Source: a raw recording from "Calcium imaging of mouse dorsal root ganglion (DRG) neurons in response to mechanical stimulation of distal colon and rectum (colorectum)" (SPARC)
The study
The authors remove the mouse colorectum with its spinal nerves and DRGs still attached, stimulate the colorectum mechanically (distension, mucosal shear) and then chemically, and record which DRG neurons respond and where they lie, across spinal levels.

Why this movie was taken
It is one of many raw recordings, not chosen for its content. It shows the T13 ganglion of a male mouse (23.8 weeks, saline group), live ex vivo, widefield. VGLUT2 sensory neurons express GCaMP6f (brighter when calcium rises). The stimulus, read from the file name, is fluid flow along the colorectal lining; onset times are not recorded. Only a small share of a ganglion's neurons serve the colon. Top: fluorescence as deposited, reduced in size. Bottom: same field, aligned, each spot's rise over its baseline relative to its surroundings (black none, white 4%), lightly smoothed; it hides whole-field changes, and movement, focus shifts, debris or dust can light it up. 174 frames, listed as 0 to 28.8 s; one frame in 10 kept, so brief events can be missed. Scale not recorded; the record's pixel size and frame rate don't fit this file.

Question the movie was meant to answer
Do any neurons in this ganglion change calcium during mucosal shear, and if so which and when?

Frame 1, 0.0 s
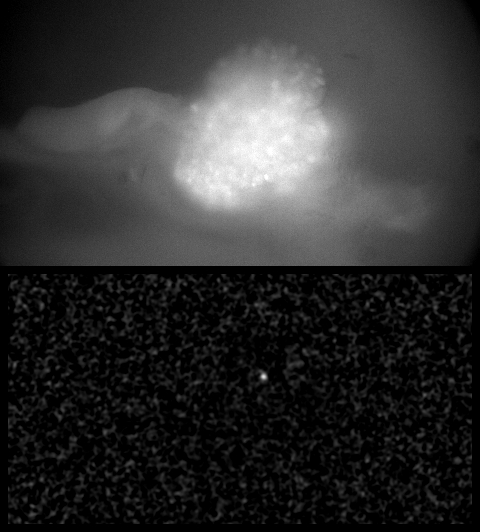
This T13 ganglion is a cluster of sensory cell bodies. Each neuron sends one axon branch out through the spinal nerve and another toward the spinal cord. At thoracolumbar levels, a small minority of these neurons are known from other work to reach the colon, mainly through the splanchnic nerves. When flow shears the colorectal lining, mechanically gated channels in a sensitive ending should depolarise it. Spikes then travel to the ganglion and invade the soma, where voltage-gated channels admit calcium and GCaMP6f brightens. The experiment asks which somata, if any, report that shear.

The VGLUT2 neurons form a dense, bright mass of rounded somata, with dimmer tissue on either side that is probably nerve or root. Their resting glow shows indicator expression plus out-of-focus light, not activity. Nearly all of them sit at baseline, but one compact, roughly soma-sized spot inside the ganglion is already a few percent above its own baseline. That neuron probably holds raised calcium, either from ongoing or spontaneous firing or from a stimulus already under way; with no onset time, I cannot tell which. A single frame also cannot exclude a focus shift, though the spot's isolation argues against whole-ganglion movement.

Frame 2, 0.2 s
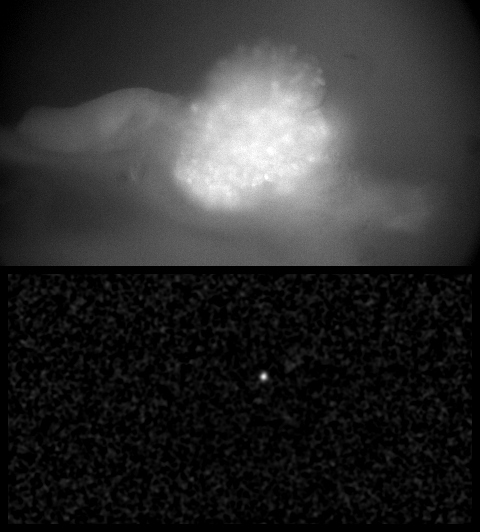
The same single neuron still holds its calcium above baseline, while nearly all the VGLUT2 somata around it stay quiet. Its signal keeps the same place and is now a cleaner, rounder soma-sized spot, at least as strong as before, so one noisy frame no longer explains it. A soma keeps calcium raised when spikes keep arriving faster than pumps and mitochondria clear it, or for a while after a burst: in DRG somata GCaMP6f is reported to need about 1-2 s to return to baseline (PMC6513768). An interval this short, on an uncertain time base, cannot separate the two.

No compact neighbour has joined it. A faint, drawn-out patch toward the ganglion's edge is weak but stronger than the flicker elsewhere; its shape is not that of a single soma, so tissue edge or out-of-focus cells are as likely as an active neuron. The main cell's isolation fits one active afferent better than ganglion-wide drive, but it does not show that this cell serves the colon. Its rise began before the recording, so it cannot be tied to the onset of shear, and spontaneous firing remains possible.

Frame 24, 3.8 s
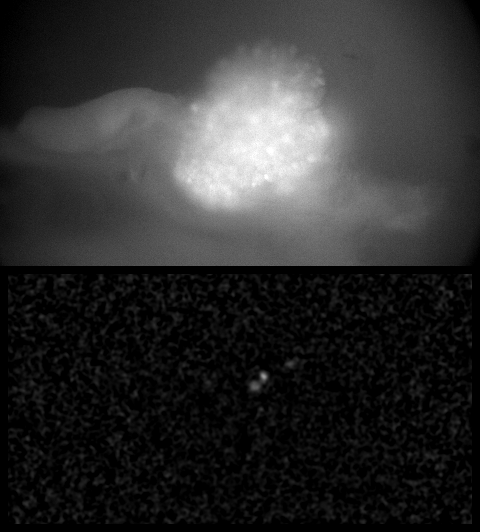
A second neuron has begun to load calcium right beside the first. It was at baseline for the first couple of seconds, emerged around 3 s, reached its peak by about 3.5 s and has just started to fall. GCaMP6f makes it broader and dimmer than its neighbour, probably because this soma lies deeper and its light scatters. A rise that builds over roughly half a second suggests a short train of spikes adding calcium faster than the soma clears it. This is the first onset the movie captures, so it is a better candidate for a shear response, though without a stimulus time it could be spontaneous.

The first neuron was strongest at about 0.7 s, stayed high until nearly 3 s, then faded by about a quarter. Its firing has probably slowed, but a brightening neighbour also lowers any signal measured against its surroundings. Their adjacency may be chance, or coupling through satellite glia, known from other DRG work.

The patch toward the ganglion's edge has kept its place and strengthened slightly, so it may be a third active cell or a group of out-of-focus ones.

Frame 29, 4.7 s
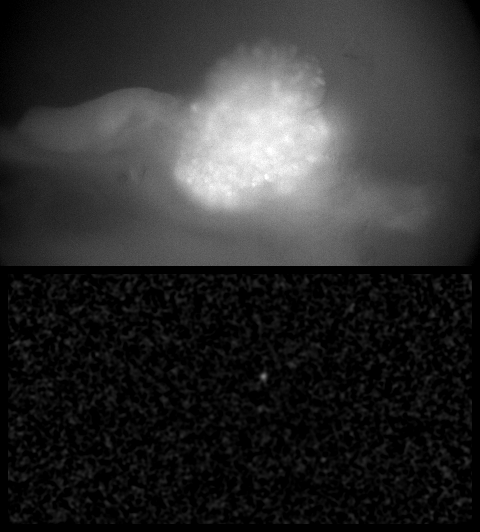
The second neuron has stopped loading calcium and cleared most of what it had. Its GCaMP6f signal fell steadily from about 3.8 s and was close to the background by 4.7 s. A rise and fall within about two seconds suggests a short spike burst, after which pumps and exchangers outpaced entry; that is about the time GCaMP6f takes to return to baseline in DRG somata (PMC6513768). The uncertain time base prevents reading a true clearance rate.

The first neuron keeps its calcium raised, though lower than before. It did not rebound as its neighbour dimmed, so background subtraction alone does not explain its decline; its firing has probably slowed. The two cells' different time courses argue against tight coupling, and the ganglion's sharpness and position stay constant, which argues against a focus shift.

The patch near the ganglion's edge brightened until about 4.2 s, while the second neuron was already fading, then slipped back to about its level at the start of the recording. Its separate timing suggests that it is not scattered light from that neuron, but a weak third cell remains unproven.

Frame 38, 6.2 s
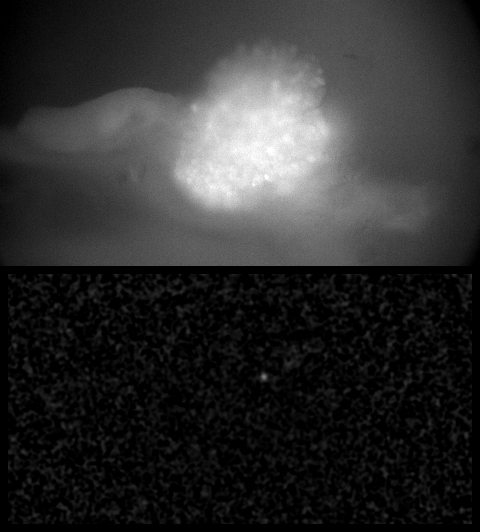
The first neuron is now holding its raised calcium rather than continuing to clear it. After dipping slightly around 5 s, its GCaMP6f signal recovered and is about as strong at 6.2 s as at 4.7 s. Clearance after a single burst should have kept lowering it, because GCaMP6f in DRG somata usually falls to baseline within 1-2 s of a spike (PMC6513768), so sparse continuing spikes probably balance extrusion.

The second neuron lost its last faint signal soon after 5 s and has not reactivated by 6.2 s, so its burst remains a single event in the kept frames. Having two neurons on such different schedules does not point to one shared, sustained drive.

The faint, elongated patch between the first neuron and the ganglion's nearby edge persists at about the level it has shown since the start. It is broader than a sharp soma and no new cell has appeared within it, so it could be light from deeper neurons or from the tissue edge rather than recruitment. Nothing yet marks the onset of a shear response.

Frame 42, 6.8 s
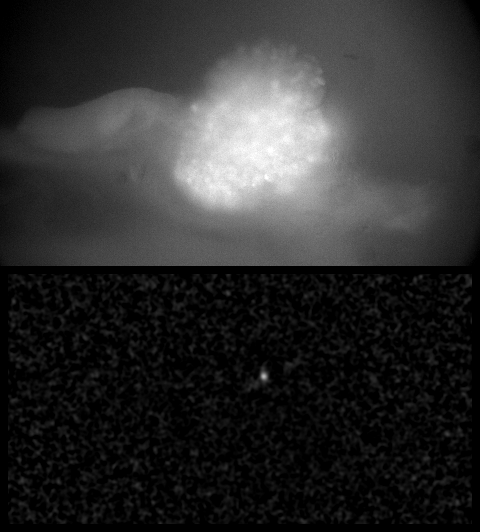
The first neuron is loading calcium again. Its GCaMP6f signal climbs in every kept frame from 6.2 s and is clearly stronger by 6.8 s, in the same place. Entry now outpaces clearance, which probably means its firing has sped up after the sparse spiking I inferred earlier. This is the first rise of this cell the movie captures from its start, so it could be a response to shear or the next burst of a spontaneously active neuron.

The second neuron shows a weak rise at the same time. A faint glow appears at its own place from about 6.5 s, well below its earlier peak but above flicker in several consecutive kept frames, so a few spikes have probably reached that soma too. Scattered light from the first neuron is a poor explanation, because that cell was stronger at the start without lighting this spot so clearly. The ganglion keeps its position and sharpness, so a shift or focus change is unlikely to drive either rise. The patch toward the ganglion's edge stays faint, and no other neuron has clearly joined.

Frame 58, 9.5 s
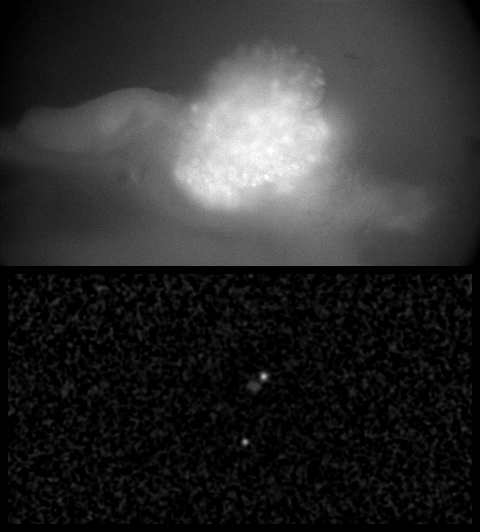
A third neuron has become active, and the second has fired again. The third soma lies well away from the first pair, near the ganglion's margin. It rose from baseline between about 7.2 and 7.8 s, lost more than half of that signal by 8.3 s, then climbed back to much the same level by 9.5 s. That sequence suggests a brief spike burst, partial clearance and then renewed firing. Its GCaMP6f spot is small and sharp, so the cell probably lies near the focal plane.

The second neuron's weak glow faded by about 7.5 s; a stronger rise began near 8.8 s, peaked around 9.3 s and has barely begun to fall. It is as broad as in its first burst and about two thirds as strong. Recurrence at the same place makes a real, deeper soma more likely than tissue movement. The first neuron climbed further until about 8.8 s and has since dimmed a little.

Onsets more than a second apart fit afferents with different thresholds recruited by shear, but also independent spontaneous bursting. Without a stimulus time, neither is excluded.

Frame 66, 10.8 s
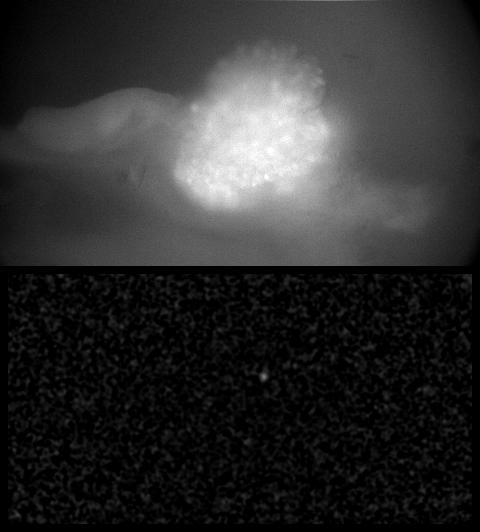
All three active neurons are losing calcium, but on separate schedules, so firing has probably slowed or stopped in each. The second neuron faded from 9.5 s and was back in the background by about 10.3 s, ending another brief event like its first. The third held its level until about 10.0 s, then lost most of its GCaMP6f signal by 10.7 s and is only faint now. The first declined more gradually and alone remains clearly raised, which suggests that some firing continues.

The third neuron's drop is quick, but it needs no other cause than clearance after spikes stop: GCaMP6f in DRG somata usually returns to baseline within 1-2 s (PMC6513768), and this cell fell about as fast in its dip near 8 s. Somata across the ganglion stay equally sharp, so a focus shift did not produce the fall. By the same measure, the first neuron's slower decline is more likely a firing rate winding down than passive clearance. No new neuron joined lastingly. The staggered endings fit intermittent bursting, but could also be afferents adapting differently to shear.

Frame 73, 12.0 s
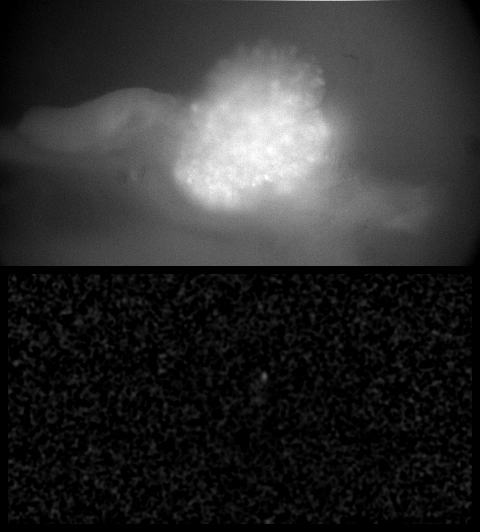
The ganglion is settling back toward baseline, with only the first neuron still clearly holding calcium. Its GCaMP6f signal sagged gradually until about 11.5 s and has since stopped falling, in the same place as before. That gentle decline fits firing that has slowed but perhaps not stopped, with pumps and exchangers only slightly ahead of entry. The third neuron's faint remainder was gone by about 11.2 s and has not returned, which completes its clearance.

From 11.8 s a weak, broad haze builds beside the first neuron. It reaches from the second neuron's place to a spot farther from the first cell, where no earlier burst was seen, so it may hold two weakly active somata: the second neuron starting again and a deeper, fourth one. Both are still barely above flicker. The ganglion has neither moved nor lost sharpness, so tissue movement is a poor explanation. No new neuron has clearly joined, and nothing here marks when shear began or ended.

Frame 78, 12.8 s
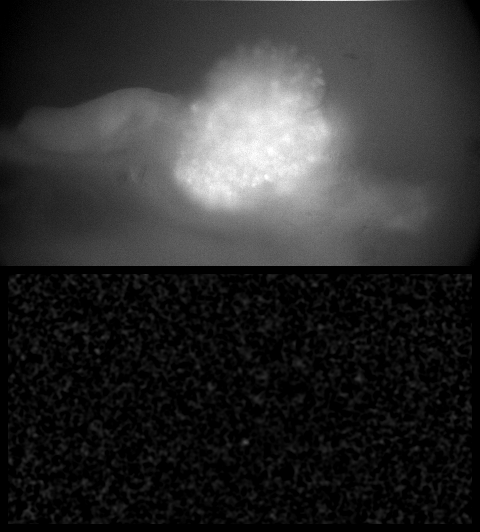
The first neuron has almost returned to baseline, so no soma now holds strongly raised calcium. Its GCaMP6f signal dimmed steadily from about 12.3 s and is barely above flicker by 12.8 s. Its sparse firing has probably stopped or nearly so, letting pumps and exchangers clear the remaining calcium. A return toward baseline after so long weakens the idea of a lasting local focus offset.

The haze beside it has separated into its parts. The part at the second neuron's place rose briefly around 12.2 s and was gone by 12.7 s, so it was probably another weak burst of that cell. The part farther away has kept its faint level through 12.8 s, which makes a fourth, deeper soma more likely. It did not vanish with the first neuron's signal, and the ganglion's sharpness is unchanged, so one focus shift cannot explain these fadings.

At 12.8 s a small, sharp spot appears near the ganglion's margin, where the third neuron fired earlier. That match of place makes the third neuron starting again the likeliest reading, though a single kept frame cannot show how long it will last.

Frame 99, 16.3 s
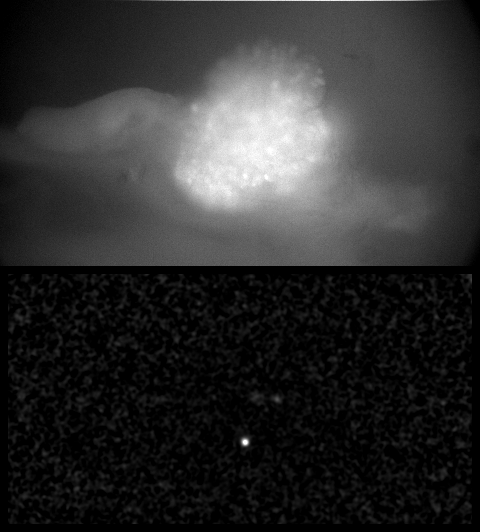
The third neuron, near the ganglion's margin, has loaded calcium strongly; I call it the margin neuron from here. Its weaker burst that began at 12.8 s lasted until about 13.7 s and had mostly faded by 14.0 s. The soma stayed nearly quiet until 15.1 s, was clearly raised by 15.6 s, and by 16.3 s its GCaMP6f signal had reached or passed the 4% display limit. A fresh spike train probably drove this entry. The signal is compact, round and at the same place as its earlier bursts, with the tissue still, so calcium explains it better than movement.

The first neuron lost its last trace by about 14.8 s. A fifth neuron, well apart from it and from the second, rose from about 14.3 s, before the margin neuron, and levelled off after 15.5 s at a weaker, compact signal. The fourth neuron's faint glow lapsed near 15.3 s and is returning by 16.3 s. These onsets, spread over about two seconds, could reflect shared drive such as shear, yet independent bursting remains possible without a stimulus time. Most of the ganglion stays quiet.

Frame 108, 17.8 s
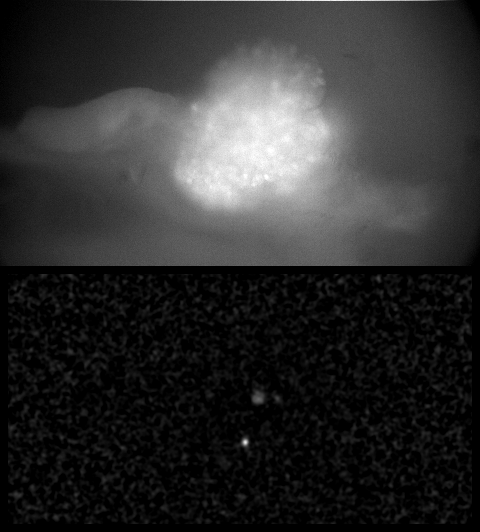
The fourth neuron, a broad, dim soma separate from the second, is loading calcium while the margin neuron begins to clear its load. The haze at its place at 16.3 s strengthened from about 17.0 s and was clear by 17.6 s, with little further rise since. It was therefore probably the start of this burst. It had glowed weakly at the same site from about 12 s, and that recurrence strengthens the case for a deeper soma that fires more than once.

The margin neuron stayed near its peak until about 17.5 s and has dimmed quickly since, but remains the brightest cell. Its firing has probably slowed, with pumps and exchangers now ahead of entry; display saturation hides the early part of the fall. The fifth neuron dipped, peaked again at about 17.5 s and is now fading, so it is not following the fourth.

These opposite courses, in tissue that keeps its position and sharpness, argue against a focus shift. They suit independently timed bursts, or afferents responding to shear with different delays and adaptation. The first neuron stays silent, and the second shows at most a brief flicker near 17.5 s.

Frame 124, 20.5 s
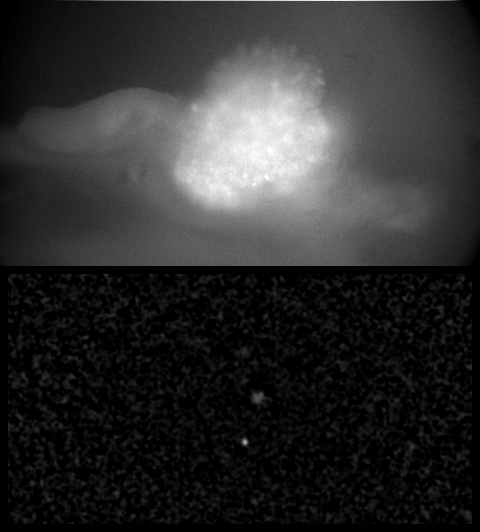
The margin neuron has fired again before finishing its recovery, so its calcium rides up and down instead of decaying from a single burst. Its GCaMP6f signal sank until about 18.1 s, climbed back by 19.1-19.6 s, then fell again to its weakest of this interval at 20.5 s. Pumps and exchangers cannot produce that second rise, so a new spike train probably let more calcium in. The ganglion stays equally sharp, so the latest fall is probably real clearance.

The fourth neuron kept loading until about 18.8-19.0 s, then lost roughly a third of its signal but still holds calcium. GCaMP6f usually recovers within 1-2 s in DRG somata (PMC6513768), so an event this long suggests that firing continues at a lower rate. The fifth neuron was only a faint trace from about 18.3 s and is gone by 20.5 s, so its firing has probably stopped.

A faint spot in a quieter part of the ganglion appeared around 19.5 s, lapsed and returned at 20.5 s in the same place. It is weak, but its recurrence hints at a sixth active neuron. Repeated, unsynchronised bursts fit spontaneous activity as well as a prolonged shear response.

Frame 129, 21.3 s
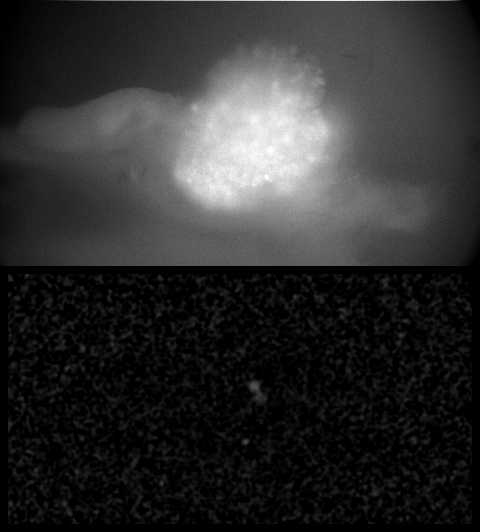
The second neuron has started to load calcium again, while the fourth, which adjoins it, and the margin neuron keep clearing theirs. The second neuron's GCaMP6f signal is only a hint at 21.1 s and clear by 21.3 s, when it outshines the fourth. A fresh spike burst probably caused so quick a rise. Its place and its broad, dim look match this cell's bursts in the first ten seconds, so the same soma has probably fired again after a quieter spell rather than a new one joining.

The fourth neuron still glows faintly in its own place beside it and the margin neuron has not shifted, so sideways movement of one active soma is ruled out. The margin neuron has dimmed steadily since 20.5 s without rebounding, which supports slowed or stopped firing. The faint sixth spot wavers near flicker.

One cell rising as its neighbours decline again looks like staggered bursting. It neither marks a shear onset nor excludes a prolonged shear response.

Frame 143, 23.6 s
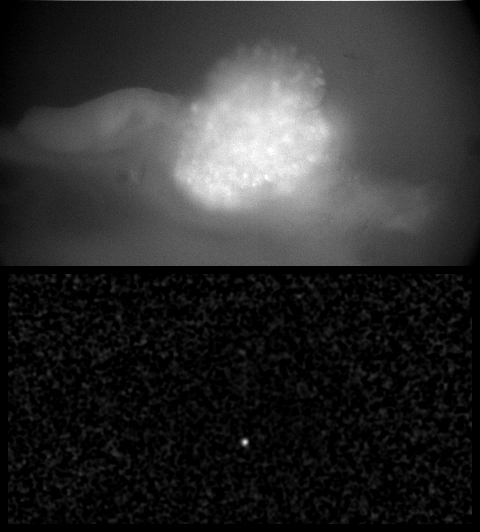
The margin neuron is loading calcium again after fully clearing its previous load. Its GCaMP6f signal was lost in the background by 22.1 s, stayed absent through 23.0 s, was clear at 23.3 s and strong by 23.6 s. A rise this fast after such a gap suggests a new spike burst, with entry suddenly outpacing extrusion.

The second neuron fired two short bursts in succession: its signal peaked at about 21.5 s, dropped by 22.1 s, rose again at 22.6 s and was lost by about 23.5 s. Clearance alone cannot make that second rise, so a few new spikes probably reached the soma. The fourth neuron beside it faded more evenly to a faint remainder, which ends its long event.

The faint sixth spot has meanwhile stayed above flicker, strongest around 21.8 and 23.0 s and weaker since, always in one place; a weakly active neuron now explains it better than noise. The ganglion's sharpness and position have not changed, so the loss of one signal and the gain of another are calcium rather than a focus trade. Repeated bursts still cannot be assigned to shear.

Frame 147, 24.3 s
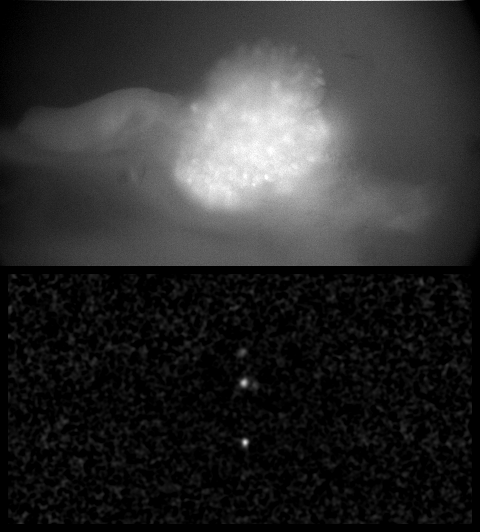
Calcium is now raised in several neurons at once, because a seventh neuron and the second have become active while the margin neuron stays loaded. The seventh soma lies just beside the second, on the side away from the first neuron and clearly apart from it; it was silent until now. Its compact GCaMP6f signal rose from a trace at 23.6 s to strong by 24.1 s, then climbed little further. A spike burst probably drove this fast entry. The second neuron's broader, dimmer glow returned at its own place from 24.0 s, though scattered light from its new neighbour could contribute.

The sixth spot, weakly raised for much of the last few seconds, strengthened from 24.0 s and is clear and soma-sized at 24.3 s, so it is probably a real, active neuron.

The margin neuron stays bright as the others rise, and the tissue does not move or change sharpness, so a focus shift does not explain these rises. Onsets within about a second suit shared drive such as shear, but chance overlap of spontaneous bursts remains possible.

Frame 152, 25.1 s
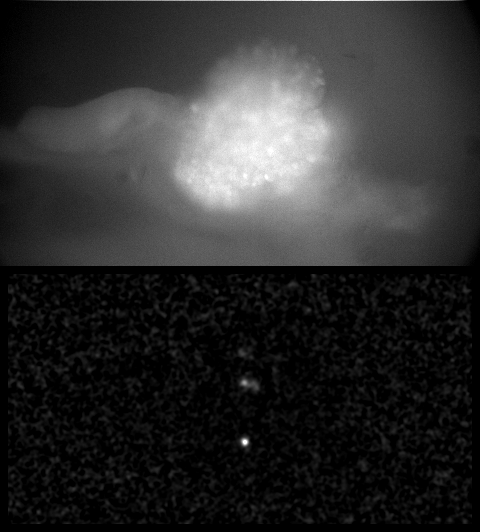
The active neurons have parted ways again, with two loading calcium while two clear it. The margin neuron, after a slight dip, climbs from about 24.6 s and reaches or passes the display limit by 25.1 s. New spikes have probably arrived before its previous load was cleared. The seventh neuron dims gradually over the same interval, so its burst has probably slowed and extrusion now exceeds entry.

The second neuron's glow weakens around 24.6 s, then clearly strengthens through 25.0-25.1 s. Because it grows while the seventh fades, light scattered from the seventh cannot explain it, which supports a separate soma firing again. The sixth neuron peaks at about 24.6 s, its strongest yet, then loses more than a third of its signal by 25.1 s, as after a short burst being cleared.

The near-coincident onsets have not become a sustained shared response. Afferents adapting differently to shear could diverge this way, as could independent bursting.

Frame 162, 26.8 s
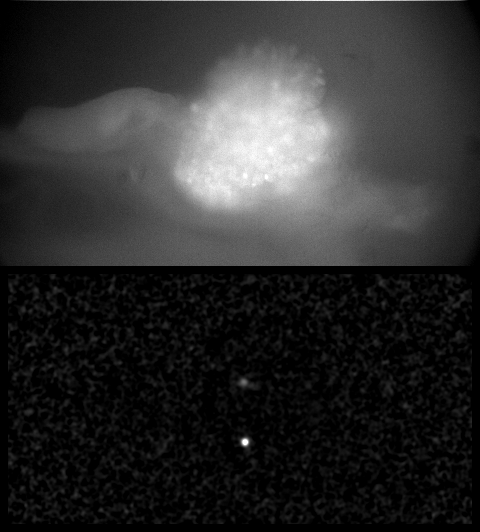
The margin neuron is keeping its calcium high while the other active cells clear theirs. Its GCaMP6f signal stays at or past the display limit from about 25.5 s to 26.8 s, apart from a slight dip near 26.4 s, and the saturated core is wider than at 25.1 s, so calcium probably kept rising. Its earlier peak stayed near the limit for about two seconds and then sank. GCaMP6f in DRG somata usually falls back within 1-2 s of the last spike (PMC6513768), so a plateau suggests that spikes continue to arrive and match or outpace extrusion.

The second neuron held its calcium until about 25.8 s, then faded quickly and is barely detectable by 26.8 s: another short burst. The seventh neuron declines more gently and remains weakly raised, so its firing has probably slowed. The sixth held a compact signal until about 25.6 s and was lost by about 26.3 s.

The ganglion's position and sharpness do not change, so these opposite trends are not a focus effect. One cell sustaining firing could be a slowly adapting afferent under shear, or a longer spontaneous burst.

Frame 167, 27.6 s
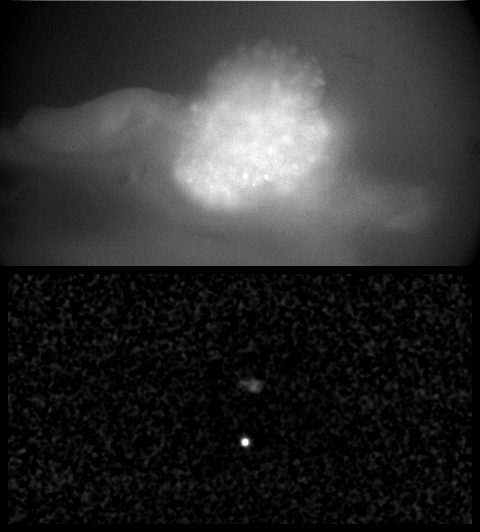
The second neuron is loading calcium again while the seventh continues to clear its load. The second neuron's GCaMP6f signal was barely detectable at 26.8 s, rose from 27.0 s and became the stronger of the pair by 27.6 s, again as a broad, dim glow. Less than two seconds after its last burst faded, this build-up suggests a fresh, modest spike train. The seventh dimmed over the same frames to a faint signal, so its firing has probably slowed further or stopped, although its brightening neighbour also lowers its measured signal.

The margin neuron stays past the display limit in an unchanged position, and its raw fluorescence relative to its surroundings holds steady or rises slightly, so a dimming hidden by saturation is unlikely. Continued firing probably sustains it. The field has neither drifted nor changed focus, so the handover between the two neighbours is a change in calcium. No other neuron has joined, so one sustained cell beside intermittently bursting neurons remains compatible with either shear or spontaneous activity.

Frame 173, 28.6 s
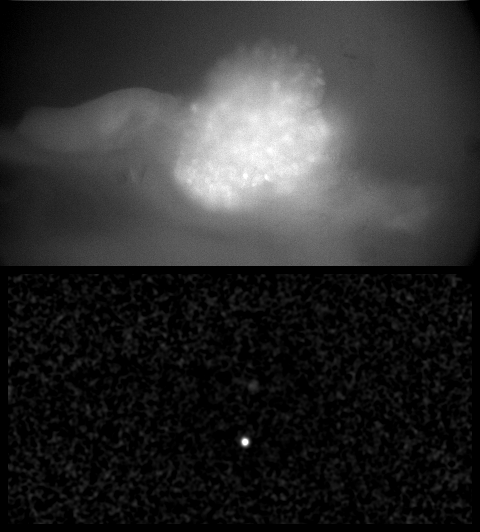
The second neuron has ended another short burst, leaving the margin neuron as the only cell with strongly raised calcium. The second neuron's GCaMP6f signal rose to its peak at about 28.0 s, its strongest burst of the movie by a little, then sank steadily to a faint, round remainder by 28.6 s. Its spikes have probably slowed or stopped, so pumps and exchangers now outpace entry. The seventh neuron's trace beside it slipped almost into the background over the same interval, nearly completing its slow clearance.

The margin neuron stays past the display limit, a plateau now lasting about three seconds, and its raw fluorescence shows no decline. Continued spiking probably sustains it. The ganglion stays equally sharp, so the pair's fading is clearance rather than defocus.

As the recording nears its end, several neurons have clearly changed calcium, some of them repeatedly and on separate schedules, while most stayed quiet. The margin neuron's response is the largest and longest lasting of the late ones, but without a stimulus time none can be assigned to shear or to the colon.

